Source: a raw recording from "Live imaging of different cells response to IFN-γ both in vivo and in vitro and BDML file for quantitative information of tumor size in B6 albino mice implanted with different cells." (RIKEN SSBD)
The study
Mouse tumour cell lines carry a two-promoter interferon sensing probe, with GAS or ISRE response elements driving the red reporter. Cells were filmed in culture and as subcutaneous tumours in mice.

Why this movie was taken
It is one of the culture recordings from the untreated arm of a proliferation assay. Panc02 mouse pancreatic adenocarcinoma cells with the ISRE version grow in a glass-bottom 96-well plate; no IFN-γ was added. Left: DIC. Right, same field: cyan is nuclear Turquoise-GL from the constitutive PGK promoter, the reference; red is mCherry-Akaluc driven by ISRE repeats; overlap looks whitish. Widefield, 40x, one plane, 327 µm wide field (0.64 µm per pixel). 11 frames at 0.0, 2.6, 4.5, 6.5, 8.5, 10.6, 12.6, 14.6, 16.6, 18.6 and 20.6 h; time since plating is unknown. Single cells cannot always be followed between frames. DIC shading was removed and red lightly smoothed. Contrast is fixed per channel, but red is weak and stretched far more than cyan, so visible red alone does not show interferon stimulation. No registration, background or bleaching correction.

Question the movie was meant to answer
Without added IFN-γ, what happens over about 20 h to cell number, arrangement and shape, and to the two reporter signals?

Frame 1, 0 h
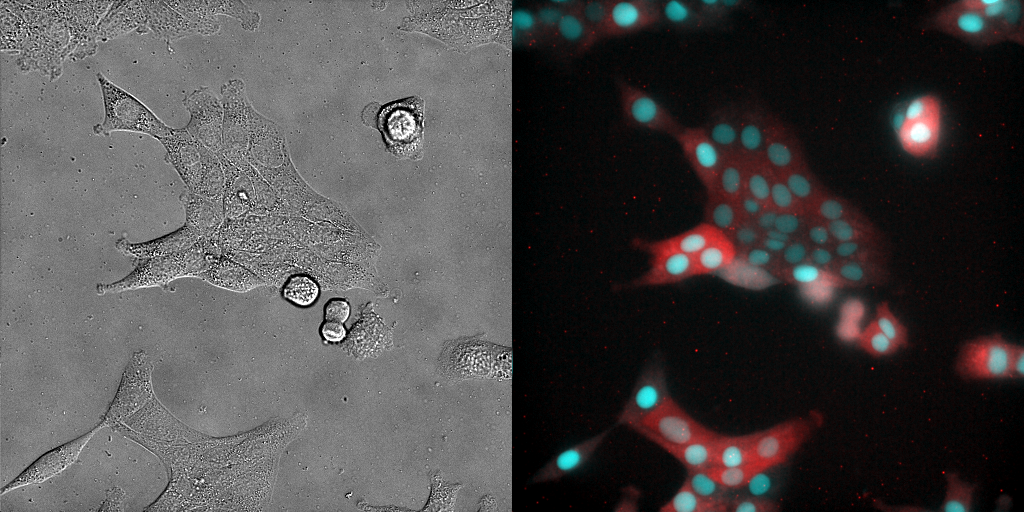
Panc02 carcinoma cells are growing here as cohesive adherent islands, with bare glass left to spread into. Each carries two reporters: PGK-driven Turquoise marks nuclei regardless of interferon, while ISRE repeats drive mCherry-Akaluc, which fills the cytoplasm. IFN-γ normally acts through JAK1/JAK2 and STAT1. STAT1 dimers favour GAS sites, so ISRE usually responds through induced IRF1 or STAT1–STAT2–IRF9 complexes, the latter being the classic type I interferon route. With no IFN-γ added, the film tests baseline growth and the ISRE promoter's resting output.

The population is already proliferating. Beside the main island of roughly 25–30 nuclei, one cell has rounded up and two rounded cells lie pressed together, probably a late division. Their Turquoise is diffuse rather than nuclear, as expected once the nuclear envelope breaks down, though they also sit above focus. A still elongated cell at the island's edge also has Turquoise spread through its body and is probably just entering mitosis. The isolated body farther off is a small clump of at least three cells, one raised on top of the others; all three keep compact nuclei, so none is clearly dividing. Edge cells extend tapered protrusions, while interior cells are flat and tightly packed.

ISRE output is uneven: a three-nucleus group at the island's edge is much richer in mCherry than its neighbours. Turquoise varies too, so integration or clonal differences, basal promoter activity and cell thickness are all plausible causes; this does not demonstrate interferon signalling.

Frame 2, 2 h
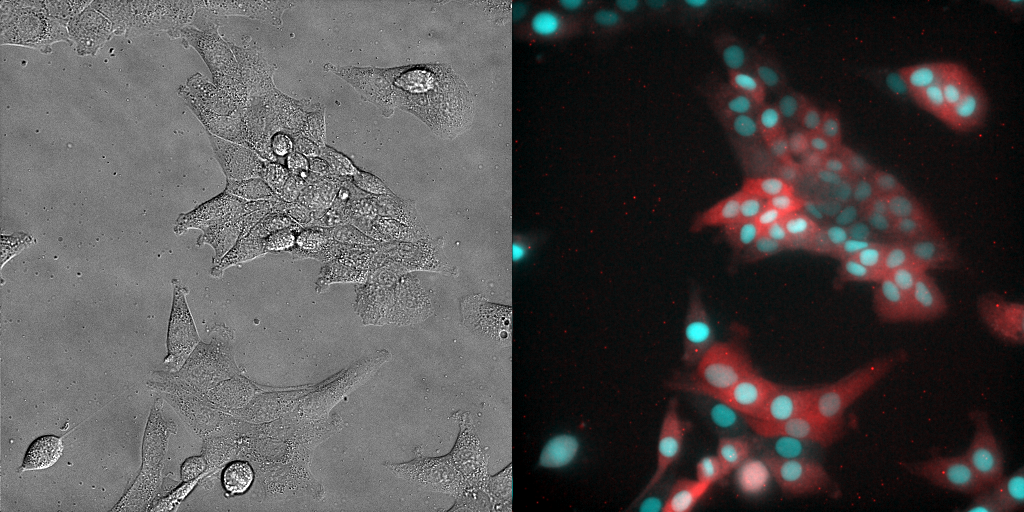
The carcinoma cells are dividing and re-spreading without added IFN-γ, apparently many of them within the same interval. The rounded pair and lone round cell by the main island are gone, and flat cells with compact Turquoise-positive nuclei line that edge, supporting mitotic exit: envelopes reform, nuclear import resumes and adhesions rebuild. The main island and its satellite cells go from about 33 cells to nearly 50 nuclei. The island was surrounded by bare glass, so incoming neighbours cannot explain much of this; its nuclei are also smaller (median about 115 against 143 µm²) and the dim ones carry less Turquoise each, as halved daughters would. Several raised interior cells, some with diffuse Turquoise, are probably still in mitosis or just out of it. All islands share an offset that is stage shift, not migration.

Elsewhere, another round cell with diffuse signal has appeared in the lower island. A formerly elongated, Turquoise-bright cell beside it has probably contracted into a raised body with diffuse Turquoise, trailing a thin retraction fibre, so both are probably in mitosis. The isolated clump has spread into a broad sheet with about five nuclei and one cell still raised, so it is viable and adherent.

The mCherry-rich patch has gone from three nuclei and an adjoining diffuse cell to about eight nuclei, close to one division each, and remains beside dim neighbours. Inheritance of a high-expressing state by daughters fits better than a shared interferon response, though lineage is not traceable.

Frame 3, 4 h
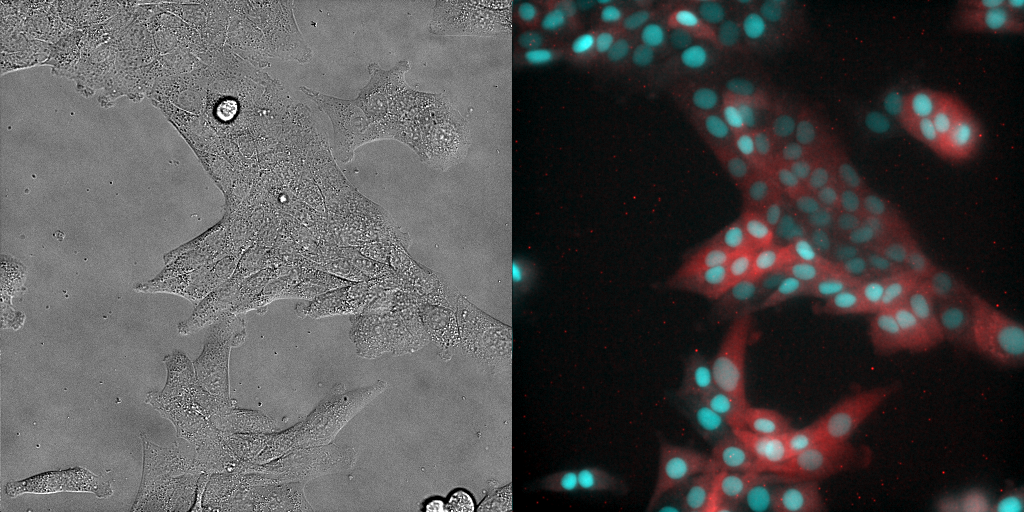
The carcinoma cells are finishing divisions and closing gaps, turning separate islands into a connected sheet. The detached cell in the lower corner, raised with diffuse Turquoise at 2 h, is now flat and elongated with two compact nuclei side by side, good evidence that it completed mitosis. The round cell in the lower island has also flattened, probably after dividing, although it lay near the edge of view. A newly rounded pair in the separate group at the lower right corner suggests another late division.

The main island now meets the sheet above and joins a formerly separate cell at its far end. An mCherry-positive cell from the lower island stretches toward it. Lamellipodial spreading and cadherin junctions probably drive this, though stage shift exaggerates movement and brings more of the upper sheet into view.

Most of the raised interior cells have flattened among the small nuclei of the main island, as daughters would when they re-spread. One refractile round cell with hazy Turquoise stands out in the island's upper part and could be dividing or loosely attached. The mCherry-rich patch persists, slightly less intense as its raised cells flatten, without neighbours brightening, giving no sign of a spreading ISRE response.

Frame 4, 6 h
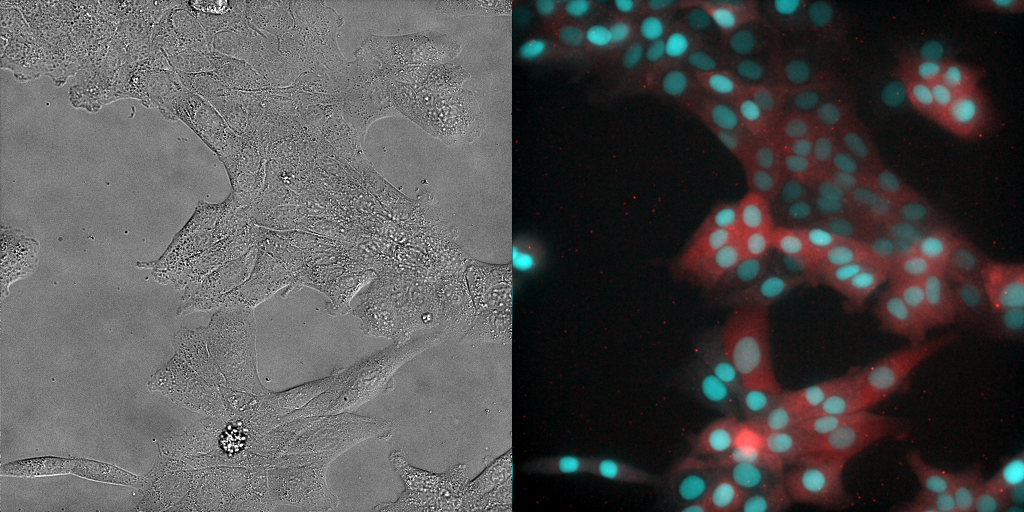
The carcinoma cells keep knitting islands into one sheet, and one cell in the lower island is now probably dying. It has rounded into a cluster of grape-like blebs with no clear compact Turquoise nucleus, which fits caspase-driven actomyosin blebbing in apoptosis, though no death marker confirms this. Its strong mCherry probably reflects reporter packed into a shrunken, thick cell rather than ISRE induction; neighbours have not brightened.

Division continues to outpace this loss. The elongated pair at lower left supports the mitosis inferred earlier: its two nuclei have moved from about 9 to 25 µm apart, and one daughter now touches the lower island. The rounded pair at the lower corner has given way to flat, spread cells.

The lower island's two mCherry-positive arms now reach the main sheet, enclosing a cell-free gap, and the upper-right cluster has broadened its contact with the sheet. Active edges probably advance until they form cadherin junctions. The mCherry-rich patch persists, still sharply bordered by dim cells.

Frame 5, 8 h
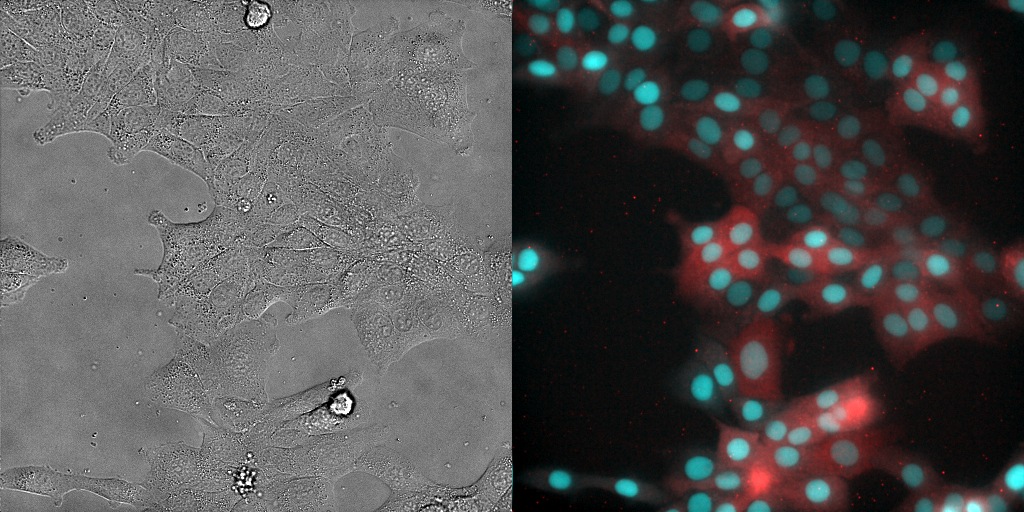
The sheet's spreading is reversed locally where one edge cell rounds up. The tapered mCherry-positive cell that bridged to the main sheet has lost that contact and its long nucleated arm is gone, reopening the enclosed gap. At the retreating end a refractile round cell now sits beside small blebs, with intense mCherry and no clear large nucleus. Mitotic rounding, which withdraws long processes, would explain this as well as apoptotic contraction would; a few blebs do not decide it, since blebs form in cytokinesis and spreading as well as apoptosis (PMC6391022). I cannot prove it is the bridging cell. Its brightness probably reflects thickness, since neighbours remain unchanged.

The earlier blebbing cell has loosened into separate bodies, strengthening the apoptosis reading for that one cell.

Elsewhere, cells keep spreading. The upper-right cluster has closed its cleft with the sheet, and edge cells push out new lobes. The lower-left daughters' nuclei have separated from about 25 to 44 µm. Two closely paired nuclei above the gap have probably also moved apart, consistent with recent daughters. The mCherry mosaic persists without a sheet-wide ISRE rise.

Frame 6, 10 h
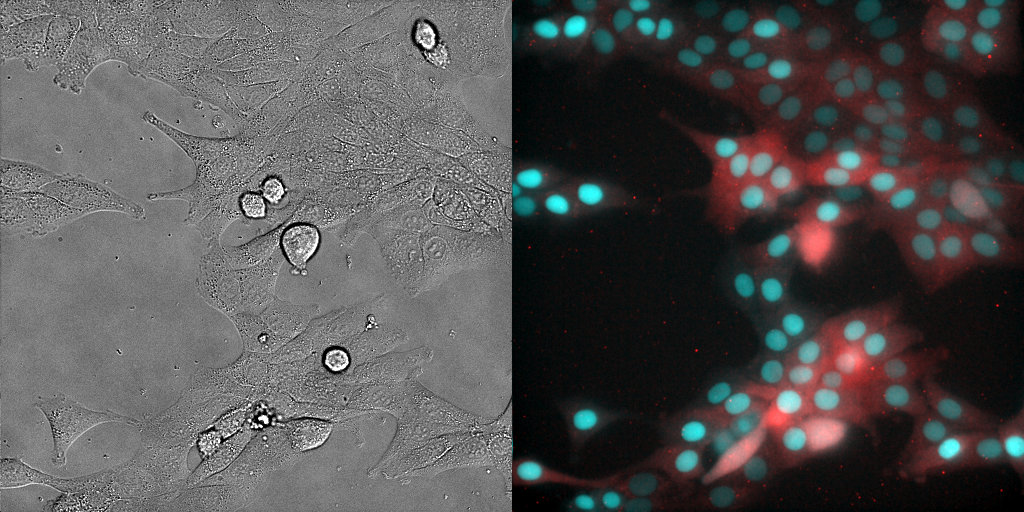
Several cells appear to have entered mitosis within the same two hours. The clearest is at the sheet's right edge: a bright, compact Turquoise nucleus has given way to one large oval of diffuse Turquoise and mCherry, as expected when the nuclear envelope breaks down. Two smooth, raised cells in the lower island show the same mixing although still elongated, so they are probably early in rounding. The large-nucleated cell of the bridge is gone; a big, mCherry-rich round cell with a blebbed tail now hangs nearby. Mitotic rounding is likely, but death is possible.

Below the mCherry-rich patch, a rounded pair, probably late in division, sits where a dim cell was and remains dim. Rounding therefore brightens cells already rich in reporter, arguing against ISRE induction.

The refractile cell near the reopened gap is probably the same one still rounded: it has not fragmented and now shows diffuse Turquoise, so a slow mitosis is more likely than apoptosis. The bleb cluster of the dying cell remains separate from it. Dim cells still hold the bridge, while patch cells push out longer processes.

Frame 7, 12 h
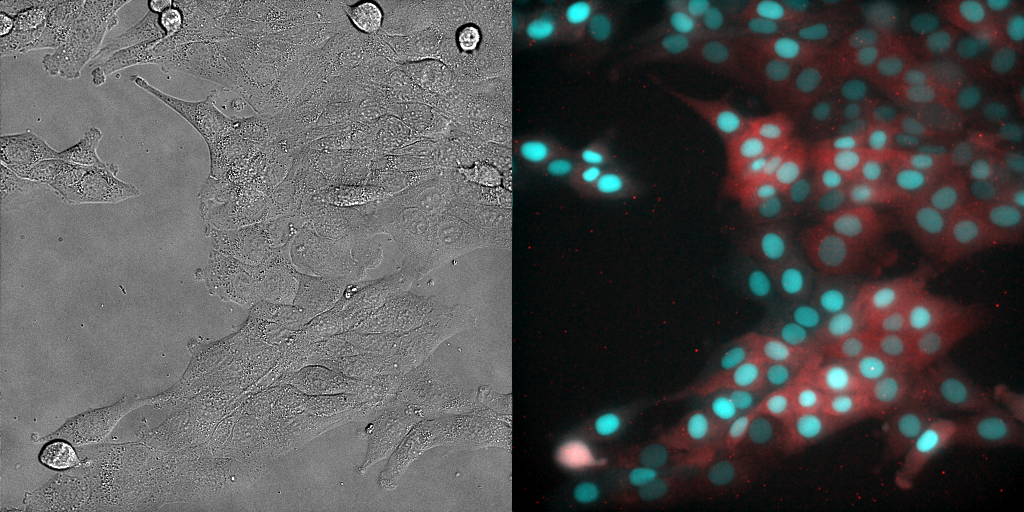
Several cells that were rounded at 10 h have now left mitosis together. The lower island's two smooth cells with diffuse Turquoise are gone, and four small, compact nuclei lie in their place, about what two divisions with rebuilt nuclear envelopes would give. The large mCherry-rich round cell has flattened behind a thin circular lamella with two pale nuclei of about 170 and 270 µm². Each carries about half the Turquoise of the single 300 µm² nucleus the bridge cell had at 8 h, so that cell very probably divided and its daughters keep unusually large nuclei. Where the refractile round cell stood, flat cells with two small pale nuclei lie side by side, probably its daughters.

These cells lost their intense mCherry on spreading and now match the surrounding mosaic, so thickness, not ISRE induction, probably made them bright.

Proliferation continues: an mCherry-rich cell at lower left has rounded with diffuse reporter, probably entering mitosis, several cells in the upper sheet have rounded, and the isolated left group has gained a closely paired set of small nuclei. The nearby solitary cell has joined the lower island. The earlier bleb cluster is gone, detached or engulfed.

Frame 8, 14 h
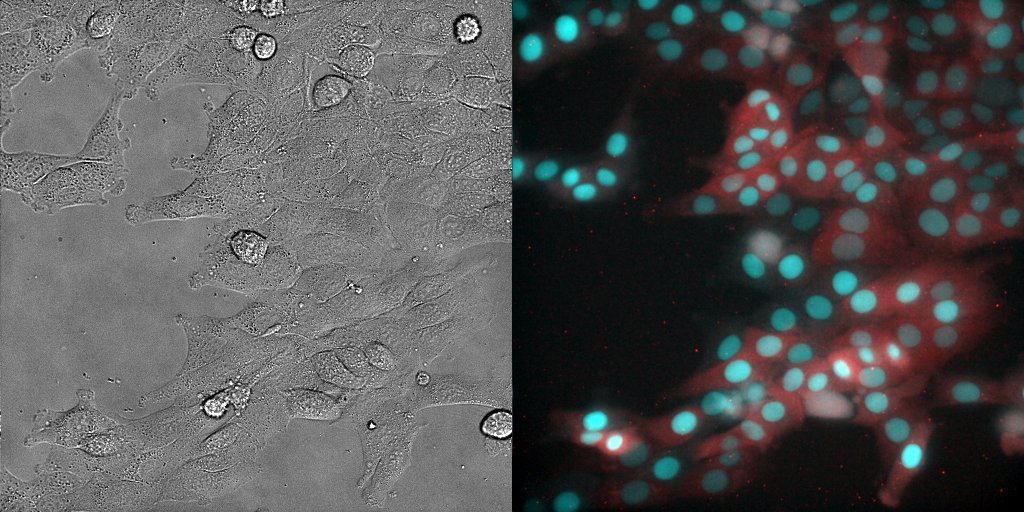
The carcinoma cells have passed another round of divisions, still without a sheet-wide ISRE rise. The mCherry-rich cell that rounded at lower left at 12 h has given way to two small, compact Turquoise nuclei side by side, at least one in strongly mCherry-rich cytoplasm. This supports mitosis and suggests the high-reporter state passes to daughters. In the lower island, raised cells with small, bright nuclei are probably also recent daughters. New rounding continues: a large oval cell at that island's margin and several cells in the upper sheet now have diffuse, mixed reporters, probably early mitosis. A cell of the dim three-nucleus group has probably also rounded, since two compact nuclei remain beside a blurred round body.

One Turquoise-bright lower-island cell has become two refractile, blebbed bodies with hazy Turquoise. A blebbing late division fits the paired bodies; early death is also possible. It shows little mCherry, so rounding and blebbing do not themselves switch on ISRE.

The isolated left group has sent a cell up to the neighbouring sheet, enclosing a new gap, while the mCherry-rich patch has lost its long upper process and extends a broader protrusion lower down.

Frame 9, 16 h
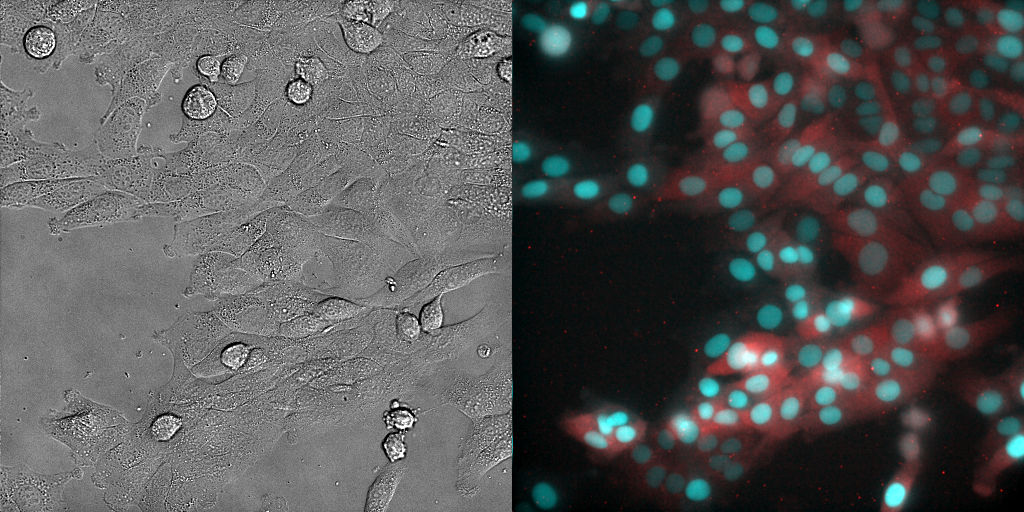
The carcinoma cells are dividing in a local burst. Where the dim group had two compact nuclei and one blurred rounded body at 14 h, five nuclei now lie: two tight pairs and one larger nucleus. That is what two divisions would give, and supports the rounding I inferred. Just below, a single nucleus has probably become another small pair. These cells stay poor in mCherry, so low reporter output also appears to persist through division.

New rounding continues. An upper-left cell with diffuse Turquoise is probably mitotic, as are raised cells at the top of the mCherry-rich patch. A blebbed, two-bodied refractile cell near the lower gap has diffuse reporter in both halves; it could be dividing or dying, though the matched halves favour division. The blebbed pair seen in the lower island at 14 h is gone, and flat cells with compact, mCherry-poor nuclei occupy that area, so it probably divided.

The left group now meets the patch, its edge cells having spread across the inlet. The patch itself is fainter and less distinct from its neighbours as its cells spread. The brightest mCherry is confined mainly to compact cells, again without a sheet-wide ISRE rise.

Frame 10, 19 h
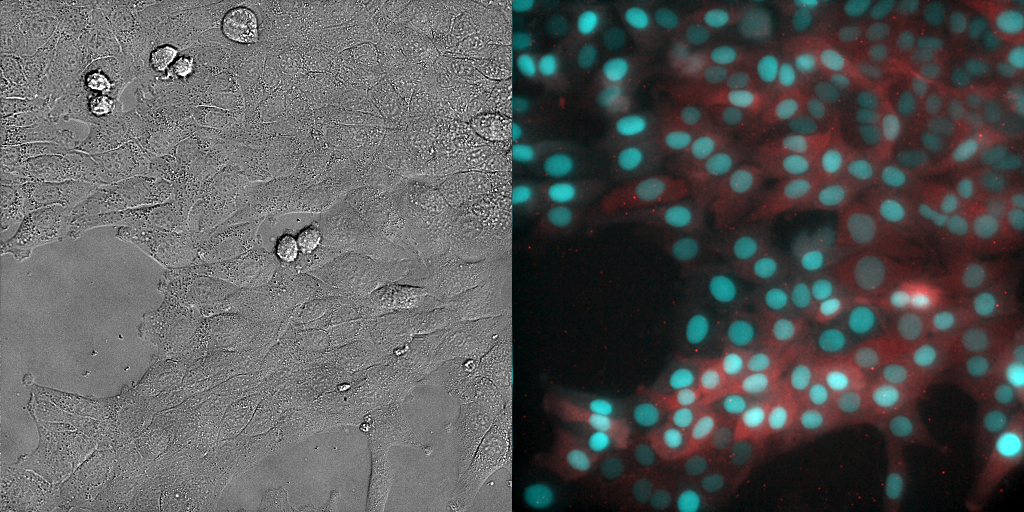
The carcinoma cells are completing the mitoses seen at 16 h and spreading their daughters into the remaining space. The gap enclosed beside the left group has shrunk to two small holes, and the large open area is narrower, so spreading as well as division closes the sheet. The upper-left cell with diffuse Turquoise is gone, with two compact nuclei close by, probably its daughters. Below the former gap, the tight nuclear pairs have separated among the dim cells as they spread. By the lower gap, the two-bodied refractile cell has given way to two flat cells whose nuclei match in size and Turquoise, about 140 µm² each, so it probably divided despite its blebs.

Division continues. A dim cell beneath the sheet's middle has probably rounded and split into two raised bodies, pulling back and exposing a small hole; both remain poor in mCherry. To its right, an mCherry-rich cell with one bright nucleus has probably become a compact pair, still strongly mCherry-positive. Raised cells in the patch have flattened, and the patch has dimmed almost to the level of its surroundings, which fits thinning and dilution rather than ISRE induction.

A blebbed upper-left pair remains ambiguous.

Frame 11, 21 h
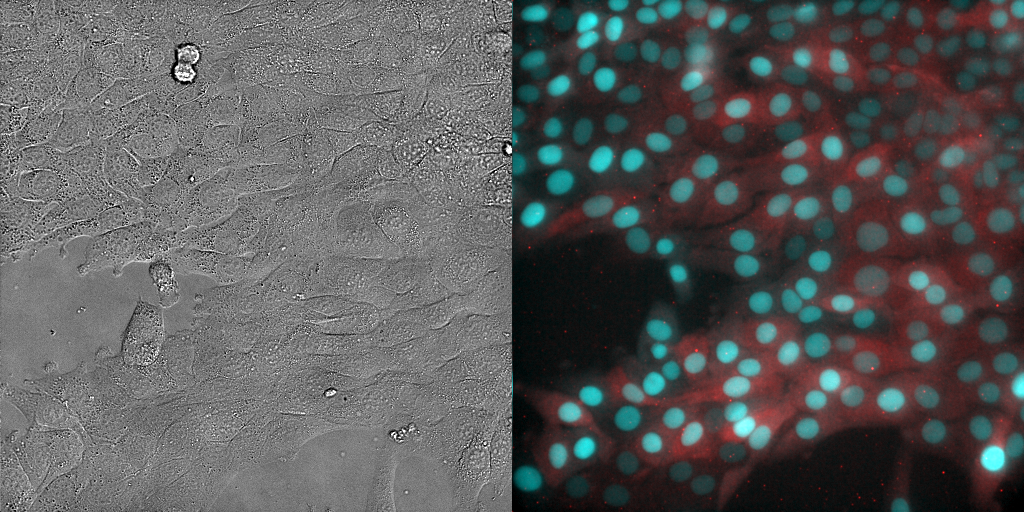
The carcinoma cells are still dividing at a free edge, and this briefly reopens space while the rest of the sheet closes. Two flat, mCherry-poor cells with large nuclei bordered the big gap at 19 h. Now raised, narrowed cells hold small Turquoise-positive nuclei there, and an open pocket cuts behind them. The clearest pair has nuclei of about 80–90 µm², each with roughly half the Turquoise of a former 190 µm² nucleus. Two divisions with daughters not yet respread would explain this, though lineage is not certain. Away from this site, the two small holes at upper left are closed and the big gap is narrower.

The mCherry-rich pair has flattened, its nuclei moving apart and its intense signal fading to its surroundings, again pointing to thickness. The dim raised pair is gone and its hole covered, fitting respreading daughters. A refractile doublet remains in the upper sheet, probably dividing.

Over 20 h, untreated cells built a nearly continuous sheet with about three times as many nuclei in view. The mCherry mosaic is still there but flatter: typical cells are as bright as at the start, while the brightest have faded and the original mCherry-rich patch no longer stands out. No sheet-wide ISRE rise is visible, though a small one could hide in such a weak signal.

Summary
Panc02 cells form cohesive sheets in which mitosis supplies cells and edge spreading occupies free glass. PGK-driven Turquoise marks interphase nuclei and becomes diffuse when cells round for division; ISRE-driven mCherry fills the cytoplasm. At 0 h the cells form separate islands, with rounded cells already present. By 2 h the main island has gone from about 33 cells to nearly 50 smaller nuclei, which points to many divisions close together. From 2 to 6 h, flattening daughters and advancing edges join the islands. One lower-island cell blebs at 6 h and has broken into bodies by 8 h, the only well-supported death. Blebbed or refractile cells at 8, 14 and 16 h were replaced by flat cells with nuclei, so they probably divided.

Between 10 and 12 h several cells round and respread, and more divide at 14–16 h, when the dim group goes from two nuclei plus a rounded body to five nuclei. By 21 h a nearly continuous sheet remains, with dividing cells still pulling back at one free edge. Cadherin junctions and actin-driven lamellipodia probably underlie the closure, but neither was labelled.

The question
Without added IFN-γ, visible nuclei roughly triple, from about 60 to about 180, and bare glass falls from nearly half the field to under a tenth. Two other untreated fields show similar rises (69 to 183 and 55 to 174), though stage shift and incoming cells prevent a true growth rate. Tapered edge cells become packed neighbours (0, 6, 16, 21 h). Nuclear Turquoise stays uneven, disperses in mitosis and keeps the same typical brightness. Typical cytoplasmic mCherry is also unchanged (median 61 at 0 h and 64 at 21 h in display units), so a sheet-wide ISRE rise or strong uniform loss is unlikely. The mosaic flattens instead: the brightest tenth falls from about 131 to 98 while the dimmest rises, probably through spreading, dilution and overlapping light from neighbours. The other untreated fields do not share this flattening. Bright rounded cells fade on spreading (10–12, 19–21 h), which points to thickness. The movie answers number, arrangement and shape clearly in direction, and the reporters within the limits of a weak signal; no IFN-γ-treated cells are shown for comparison.

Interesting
1. ISRE output looks heritable for hours but not fixed. An mCherry-rich patch goes from three nuclei to about eight at 2 h and stays distinct beside dim cells until about 14 h, then fades to the level of the sheet by 19–21 h. Integration site, clonal chromatin or basal ISGF3 activity could set the level; sister cells share transcriptional activity in other systems (PMC6418128), and unphosphorylated ISGF3 may support basal ISRE genes (PMC10743977). Spreading or decay of an earlier activation could explain the fading. The fading is fairly certain, its cause unknown. Tracking at 5–10 min intervals, subcloning, mCherry/Turquoise ratios, and JAK inhibition or IFNAR blockade would separate these.

2. Neighbouring cells often divide together, as in the main island at 0–2 h, the lower island at 10–12 h and the dim group at 14–16 h. They may be sisters or cousins, whose cycle lengths are correlated in other cancer cells (PMC7018508), or may share local cues such as released space. Confidence is moderate, because two-hour sampling can create apparent clustering. FUCCI lineage tracking with a permutation test would help.

3. One cell with a large, pale nucleus in the lower island (about 230 µm² at 0 h, 300 at 8 h, against a typical 150) rounds at 10 h and appears as two pale nuclei at 12 h with about half its Turquoise each. These grow to about 270 and 340 µm² by 21 h. A higher ploidy that still divides in two is possible, as is a flat cell with a long cycle. The division is probable, the ploidy only a guess. DNA-content staining and nuclear volume in 3D, linked to longer lineages, would test this.

